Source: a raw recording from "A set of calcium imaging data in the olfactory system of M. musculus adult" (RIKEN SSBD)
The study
In vivo two-photon GCaMP imaging (Olympus FV1000) at several levels of the adult mouse olfactory system, comparing activity during nasal airflow (natural breathing, artificial sniffing or continuous flow) and during odors at several dilutions.

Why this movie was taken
It is one odor trial of many, valeraldehyde at 1:100 (dilution inferred from the file name), in a living tracheotomized mouse with artificial sniffing, one cycle per 0.6 s (inferred). GCaMP3 (brighter when calcium rises) is in mitral/tufted cells of the olfactory bulb; the signal is inferred to be their dendrites in glomeruli. Both panels show the same 509 x 509 µm field, 1.99 µm per pixel. Left: fluorescence in gray, fixed contrast. Right: dF/F against the mean of 48-53 s; black no change, red +30%, yellow +80%, white +150% or more, blue -25%, cyan -50%. 88 frames, 0.429 s apart, cover 39.9-77.3 s of an 81 s recording. Stimulus times are not recorded; onset near 55 s is inferred, offset unknown. Frames are 3-frame running means, without motion or bleaching correction. Single sniffs cannot be resolved; fast flicker or banding may be aliasing.

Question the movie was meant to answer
Does calcium in the mitral/tufted cell processes change during the odor trial, and if so where, when, in which direction and for how long?

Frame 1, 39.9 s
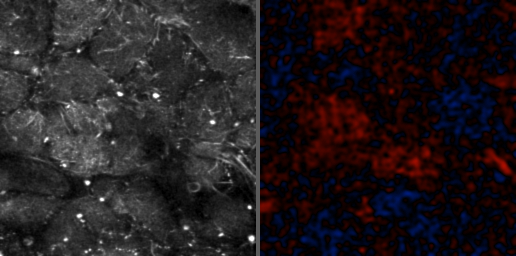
The surface of a living mouse's olfactory bulb is at rest here, before the inferred odor onset, with mitral/tufted dendrites showing only modest calcium fluctuations. GCaMP3 outlines rounded, tightly packed domains roughly 100 µm across, which fit glomeruli filled with fine dendritic tufts. Thin bright fibers, probably dendrites, cross or enter some of them, and the darker gaps probably hold unlabelled cells and vessels. The compact bright spots could be small cell bodies or autofluorescent material.

From other work, each glomerulus collects axons of sensory neurons expressing one odorant receptor. Their glutamate depolarizes the mitral/tufted tufts, calcium enters, and local interneurons restrain the output. An odor therefore recruits a particular set of glomeruli and can suppress others. Airflow alone can also drive input, because many sensory neurons respond to mechanical stimulation. The trial asks what valeraldehyde adds to artificial sniffing.

At this moment several glomerulus-sized patches, notably in the brightly labelled central-left cluster and its neighbour, sit slightly above their later 48-53 s reference, while others sit slightly below. These coherent patches suggest ongoing, perhaps sniff-driven, activity that differs between glomeruli. Slow drift or bleaching could contribute, though bleaching alone would not explain the patches below reference; the fine speckle is mostly noise.

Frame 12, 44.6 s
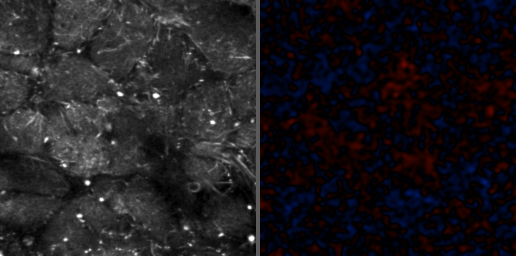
The resting bulb settles toward its pre-odor reference, and activity in the mitral/tufted tufts wanes without any glomerulus being strongly recruited. Tufts in the brightly labelled central-left cluster lose most of their excess calcium signal within about a second, recover weakly near 42.9 s, then fade again. The neighbouring patch keeps a small elevation until about 43.8 s and is barely above reference now. Meanwhile, a glomerulus on the opposite side, below reference at 40.8 s, has drifted back up to it.

Because these territories move in opposite directions and on different schedules, bleaching or a uniform focus drift cannot explain them all. Probably each glomerulus receives its own fluctuating input, from airflow or spontaneous receptor firing, shaped by local inhibition. Sampling close to the sniff rate could also turn sniff-locked calcium into such slow waxing and waning. The brief rise along the bright fibers at 39.9 s has no matching dip and the tissue is laterally steady, so it could be dendritic calcium or a slight focus change. This unsteady baseline is what any odor response must exceed.

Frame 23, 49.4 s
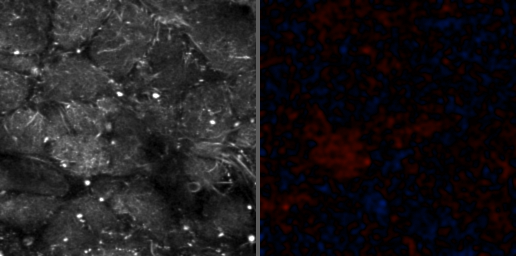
The resting bulb keeps fluctuating glomerulus by glomerulus, with no sustained or field-wide recruitment before the inferred odor onset. At 45.5 s, tufts in the glomerulus on the far side of the field dip below reference, and they are back near it by 47.6 s. At 48.5 s, one compartment of the brightly labelled central-left cluster dips alone. By 49.4 s that dip is gone, and its adjoining, brightest compartment is modestly elevated across its whole width.

This sharp separation between touching territories, with the tissue otherwise steady, suggests that the cluster holds at least two separately driven glomeruli rather than one unit. Each probably follows its own airflow-driven or spontaneous receptor input, with dips reflecting weaker excitation or local inhibition; aliased sniff rhythms remain possible. The generally flatter map from about 48 s is partly built in, because these frames now contribute to their own reference.

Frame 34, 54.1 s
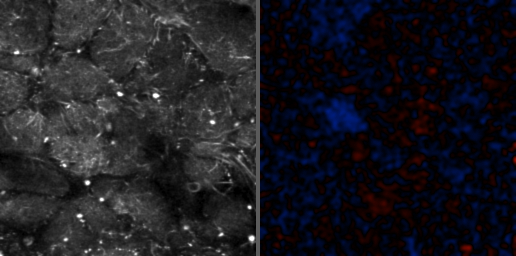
The mitral/tufted tufts are still in their baseline regime up to 54.1 s. Calcium swings up and down in individual glomeruli, but no glomerulus is recruited in a sustained way. In the brightly labelled central-left cluster, the brightest compartment goes from elevated at 49.4 s to slightly below reference at 50.2 s, together with its dimmer neighbour. By 51.9 s these two have split, the brightest low and the neighbour slightly high. The third territory, just above them, rises to a peak near 52.4 s and falls clearly below reference by 54.1 s, when a glomerulus near the edge of the field is also low.

Tufts that dip together and then oppose each other probably receive partly shared drive, such as airflow, plus their own receptor input and local inhibition; aliased sniffing may contribute. The cluster therefore seems to hold at least three territories, not just two. The latest dips resemble earlier reversals, so they are not evidence of odor suppression.

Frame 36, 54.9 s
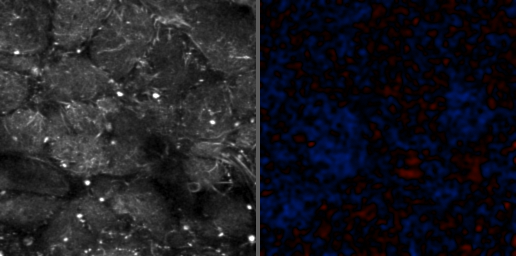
The mitral/tufted tufts still show no odor recruitment at 54.9 s; calcium lows are shifting between glomeruli while the bulb stays close to its resting level. In the central-left cluster, the territory above the brightest compartment stays about 10% low through 54.5 s, then recovers about halfway by 54.9 s. The brightest compartment, near reference at 54.1 s, slips about 5% below it over the same interval, so the two territories fall out of step. A glomerulus on the far side of the field also sinks gradually, while the one low at the field edge recovers.

This staggered pattern fits separate, weakly fluctuating inputs better than a shared inhibitory wave, though aliased sniffing could stagger the lows. A faint rise of only a percent or two appears in a fiber-crossed patch just below that far-side glomerulus and in the dark tissue between it and the cluster. Both rises lie within the resting fluctuations, so neither marks odor onset.

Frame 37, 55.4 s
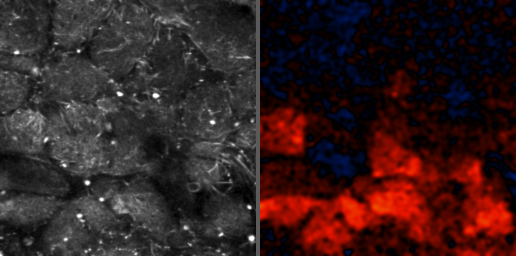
The mitral/tufted tufts are now abruptly and strongly recruited, almost certainly by the odor reaching the nose. Within one 0.43 s step, calcium climbs by roughly 15-35% in several neighbouring glomeruli on one side of the field, far beyond any baseline swing. One of them also brightens in raw fluorescence. The active territories fill whole glomeruli and stop at narrow, less active gaps, as expected if valeraldehyde excites particular receptor types whose axons release glutamate onto those tufts.

The brightest compartment of the central-left cluster stays slightly below reference while the glomeruli flanking it rise, so its receptors are probably insensitive so far; the dip matches baseline and does not show inhibition. The opposite half of the field is still nearly flat, but line-by-line scanning could delay its apparent response.

The faint patches at 54.9 s lie where calcium now rises, so they may have been the first edge of this response, which frame averaging blurs in time.

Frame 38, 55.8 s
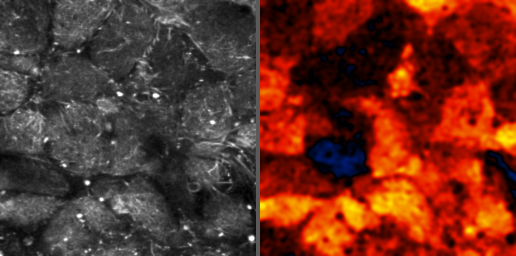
The odor response has spread from one side of the field to most of the mitral/tufted tufts, while the first responders climb further, mostly to 45-70% above reference. Glomeruli flat or slightly low at 55.4 s now join: the fiber-rich one on the far side rises about 35%, and its neighbour at the field edge reaches about 75%. Such broad recruitment fits a concentrated odor activating many receptor types. The apparent spread is not necessarily neural propagation, because line-by-line scanning and frame averaging can stagger a nearly simultaneous onset.

Selectivity persists. One large territory stays near reference, and the brightest compartment of the central-left cluster is now more uniformly below it. That dip of about 5% is still no larger than its resting ones, so it only hints at suppression, whether by local interneurons or by a loss of ongoing excitation.

Two compact bright spots, including one inside the fiber-rich glomerulus, form holes in the response, which favours autofluorescent material or unresponsive cells.

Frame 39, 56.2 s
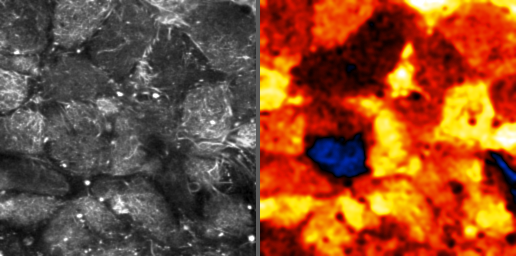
The odor response deepens in both directions: calcium surges further in many mitral/tufted tufts while one compartment is now suppressed. The fiber-rich glomerulus on the far side more than doubles its rise, to about 85% above reference, and brightens in raw fluorescence. Its edge neighbour approaches the top of the scale, and a small patch of bright processes roughly doubles to about 70%. The first responders keep climbing too, though mostly by smaller steps, so recruited glomeruli differ in time course, perhaps through receptor adaptation or feedback inhibition; frame averaging may stretch the later rises.

The brightest compartment of the central-left cluster drops to roughly 10% below reference and dims in raw fluorescence, with a sharp border against its rising neighbour. This is about twice its largest baseline dip and makes odor-driven suppression likely. Local interneurons could reduce its ongoing excitation, or its receptor input could fall: in earlier imaging, suppressed mitral/tufted calcium nearly always came with reduced glutamate release onto the same glomerulus [PMC8059884]. The thin negative strip along far-side fibers is not a sideways shift, since the tissue has barely moved, but a focus change remains possible. The large quiet territory rises only faintly.

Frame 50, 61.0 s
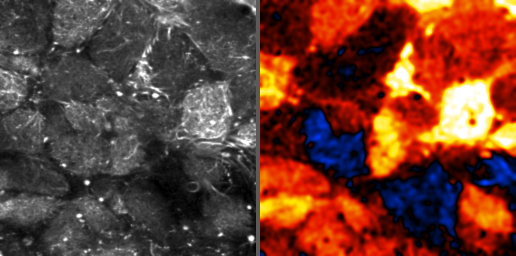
Mitral/tufted tufts now sort into distinct response types: sustained, fading, and excited then suppressed. Calcium in most responders peaks around 57.1 s. The fiber-rich glomerulus then stays near +150%, visibly brighter in raw fluorescence, which argues for continuing receptor drive. The excited territory beside the suppressed compartment declines slowly, by about a third, while a glomerulus on the cluster's other side fades nearly to reference.

Most striking, a broad territory below the cluster, up about 30-70% at 56.2 s, loses most of that by 57.1 s and then sinks more slowly to a few percent below reference. Such a rapid collapse fits strongly adapting receptor input, delayed inhibition by periglomerular or other interneurons, or both; glutamate release onto mitral/tufted tufts can itself adapt quickly at higher odor concentrations [PMC8059884]. The shallow undershoot suggests that ongoing activity also falls, but cannot separate these causes. The cluster's suppression meanwhile extends into part of the adjoining territory from about 58 s.

The far-side negative strip widens into a lasting patch about 10% low that a sideways tissue shift does not explain, so suppression is likelier there than before; a small focus change remains possible.

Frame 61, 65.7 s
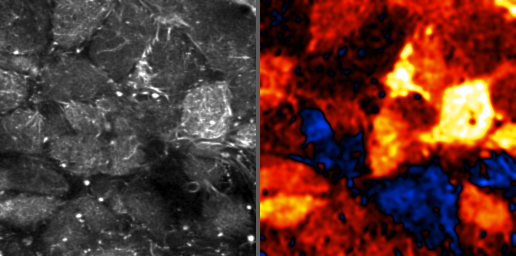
The odor response is now wearing down at different rates in different glomeruli, with no sudden, field-wide fall that would mark odor removal. Calcium in the excited territory beside the cluster slips from about 65% to 50% above reference. A small elongated neighbour below the cluster loses most of its rise, mainly between 61.8 and 64.0 s, and several edge glomeruli also fade. The fiber-rich glomerulus and the bright processes weaken only slightly. Part of a territory beside those processes instead climbs from about 30% to 40% by 64 s, then holds.

Bleaching or one common decline in odor would not readily produce such divergence. Receptor adaptation at different rates, with interneuron feedback, probably shapes each output; the late riser may be released from inhibition.

Suppression persists as well. The broad, briefly excited territory deepens slightly, to 5-10% below reference, so its low outlasts the fading excitation. In the cluster, the brightly labelled body wavers and is closer to reference by 65.7 s, while the dimmer adjoining territory stays steadily about 13% low, so the two are probably controlled separately.

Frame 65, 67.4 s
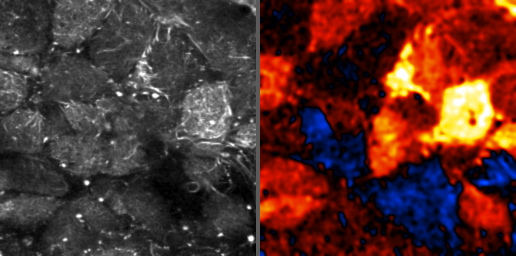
Some mitral/tufted tufts now abruptly lose drive, possibly because the odor is starting to leave the nose. The brightly responding glomerulus at the field edge below the cluster holds near 50-60% above reference through 67.0 s, then drops to roughly 30% in one step and dims in raw fluorescence. Its elongated neighbour, the responder across the field's lower half and the weakly excited tissue between them weaken at the same moment.

A shared, sudden fall fits loss of receptor input better than the slow, glomerulus-specific adaptation seen before. The fiber-rich glomerulus and bright processes hardly change, so a brief network or sniff-related dip remains possible. However, the tissue falling now is on the same side that appeared to respond first at 55.4 s, so line-by-line scanning probably delays the apparent fall elsewhere.

Suppression does not lift. The cluster's brightly labelled body hovers about 5% low, its dimmer adjoining part about 13% and the broad suppressed territory 5-8%, so inhibition or weakened excitation still holds these tufts down.

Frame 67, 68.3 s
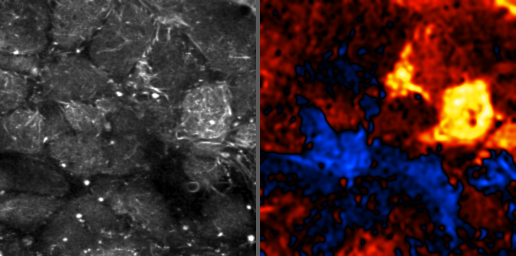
The odor response is now collapsing in most mitral/tufted tufts, as expected if valeraldehyde is leaving the nose and receptor glutamate release is falling. The excited territory beside the suppressed compartment drops from roughly 50% above reference at 67.0 s to 25% at 67.8 s and to about reference now, and dims in raw fluorescence. Glomeruli along the edges and below the cluster lose most of their rise. The fiber-rich glomerulus and bright processes now fall too, to roughly 90% and 55-65% up, so odor offset is likelier than the brief dip I allowed at 67.4 s. Their slower return may reflect persistent receptor drive or a larger calcium load still clearing.

Withdrawing excitation does not simply restore the suppressed tufts. Suppression in the cluster deepens to about 17%, and some former responders undershoot, suggesting lingering interneuron inhibition or reduced airflow-driven input. The glomerulus at the core of the broad suppressed territory instead recovers to reference while the dark tissue beside it stays about 10% low, and a responder at the lower field edge starts to rise, so each glomerulus leaves the odor on its own schedule.

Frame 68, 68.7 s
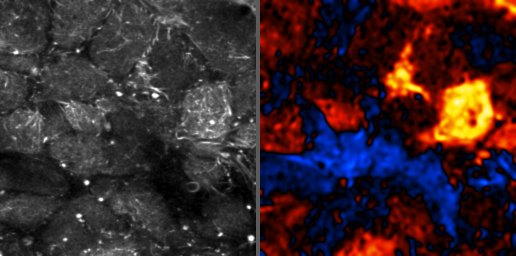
The odor response keeps draining away, and more mitral/tufted tufts now pass through reference into an undershoot. The dimly labelled territory beside the cluster's suppressed compartment moves from about reference to 12% below it, so the two nearly merge into one low region. Toward the opposite field edge, several weak responders slip from slightly positive to about reference or just below. Lost receptor drive alone would stop near baseline, so lingering interneuron inhibition or weaker airflow-driven input probably contributes.

The fall is not uniform. The fiber-rich glomerulus and bright processes lose only another 10% or so, remaining roughly 75% and 45% up, while an edge glomerulus beside them drops clearly. Just above the suppressed compartment, a brightly labelled, fibrous territory rises to about 20%, and the responder at the lower field edge brightens to about 33%, three times its level at 67.8 s, as if released when the odor ended. These tufts may be regaining sniff-driven input, but a brief rise could be aliased sniffing. Their sharp separation from suppressed neighbours argues against bleaching or one uniform shift in focus.

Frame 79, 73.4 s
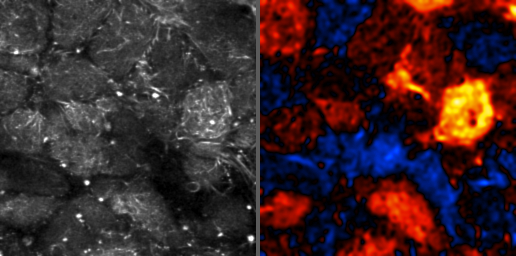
The mitral/tufted tufts have entered a slow after-phase of the odor response, in which some glomeruli rebound while others remain excited or suppressed. The glomerulus below the cluster that was briefly excited and then slightly suppressed climbs steadily from near reference at 68.7 s to about 25-30% above by 71.7 s, then holds and looks brighter in raw fluorescence. The dim part of the cluster that was suppressed during the odor likewise crosses to slightly above reference. Waning inhibition together with renewed sniff-driven input could produce these reversals, as could residual odor at a lower concentration. A fan-like glomerulus at the near field edge instead peaks around 69.6-70.4 s and fades.

The fiber-rich glomerulus declines only slightly, to about 65%, and the bright processes somewhat more. Such slow decay far outlasts typical GCaMP3 decay, a few tenths of a second in heart cells [PMC4630588], so lingering receptor or network drive now seems likelier than the slow calcium clearance I suggested; glutamate release onto tufts can outlast an odor in some glomeruli [PMC8059884].

In the cluster, the brightly labelled compartment recovers partway, to about 10% low, while its dim neighbour on the other side stays about 15% low. Two glomeruli near the far upper edge remain only a few percent low, so recovery remains glomerulus-specific.

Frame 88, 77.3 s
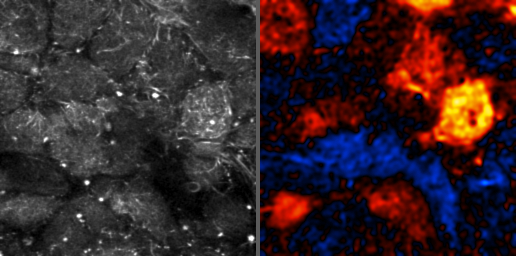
The mitral/tufted tufts end the recording still away from rest, each glomerulus on its own course. The rebounding glomerulus below the cluster holds near 20-30% above reference through 76.0 s, then falls to roughly 10% by 77.3 s, and a lower-edge responder fades almost to reference. The overshoot was therefore transient, perhaps a burst of sniff-driven input after inhibition waned, or the last residual odor. The dim glomerulus beside the bright processes instead rises by 74.3 s and stays raised, and the dim part of the cluster that was suppressed during the odor climbs to nearly 20% above reference. The fiber-rich glomerulus remains roughly 60% up, so drive probably persists locally.

The cluster's brightly labelled compartment wavers between about 7% and 13% low, so its recovery has stalled rather than reversed. Its dim neighbour eases slightly, leaving both about 10% low. Lingering inhibition or weaker airflow-driven input could explain this. Slow focus drift may contribute, but bleaching is probably small, because the large quiet territory ends close to reference, and neither explains the opposing changes. Full recovery lies beyond this movie.

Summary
In the olfactory bulb, sensory axons expressing one receptor converge on a glomerulus and excite mitral/tufted tufts, while local interneurons restrain them (known from other work). From 39.9 to 54.9 s, calcium in these tufts only wavered within about 10% of reference, each glomerulus on its own schedule, probably with airflow or spontaneous input. At 55.4 s several glomeruli rose abruptly, and by 56.2 s most of the field was excited, although one large territory stayed nearly quiet and the brightest compartment of the central-left cluster fell about 10% below reference. Most responders peaked near 57.1 s, then diverged: some sustained, some faded, and one broad territory passed from excitation to slightly below reference. A steep, shared fall at 67.4-68.3 s probably marks odor leaving the nose. Afterwards some glomeruli undershot, others rebounded around 70-76 s, and the fiber-rich glomerulus remained roughly 60% up at 77.3 s. Excitation, probable suppression and slow recovery therefore differed between neighbouring glomeruli.

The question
Yes, calcium changed, in both directions. Excitation was widespread from 55.4 s, lasted about 12 s in many glomeruli, and outlasted the recording in the fiber-rich one (56.2, 68.3, 77.3 s). Suppression held the cluster's brightest compartment from about 56 s, usually 5-10% low, deepening to about 17% as the excitation collapsed, and it was still low at 77.3 s. The frames at 39.9 and 54.9 s show how small baseline swings were. The same onset, suppressed compartment and shared fall recur in two repeat trials of this odor. The movie answers clearly for direction, place and approximate timing, but only partly for cause and full duration: stimulus times are unrecorded, there is no air-only control, and late weak changes could include drift.

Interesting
1. The suppressed compartment bordered strongly excited tufts sharply at 56.2 s. This could be targeted lateral inhibition, or reduced glutamate input, which accompanied nearly all mitral/tufted suppression in earlier imaging [PMC8059884]. Suppression is small but repeatable; its mechanism is open. Image glutamate and sensory axon terminals in the same glomeruli, and block GABA receptors locally.

2. A broad territory below the cluster was excited at 56.2 s, lost most of its rise by 57.1 s, then went slightly below reference; the glomerulus at its core rebounded to 25-30% near 71.7 s. Rapidly adapting input, or delayed inhibition followed by release, could explain this. The sequence is fairly certain, since it also recurs in the repeats. Vary odor duration and sniffing.

3. The fiber-rich glomerulus stayed high about 9 s after most others collapsed, longer than GCaMP3 decay should allow. Odor lingering on sensitive receptors, or persistent network drive, could sustain it. The persistence is certain, its size varies between trials, and the cause is open. Test dilutions, monitor odor at the nose, and compare axon-terminal with mitral/tufted calcium.

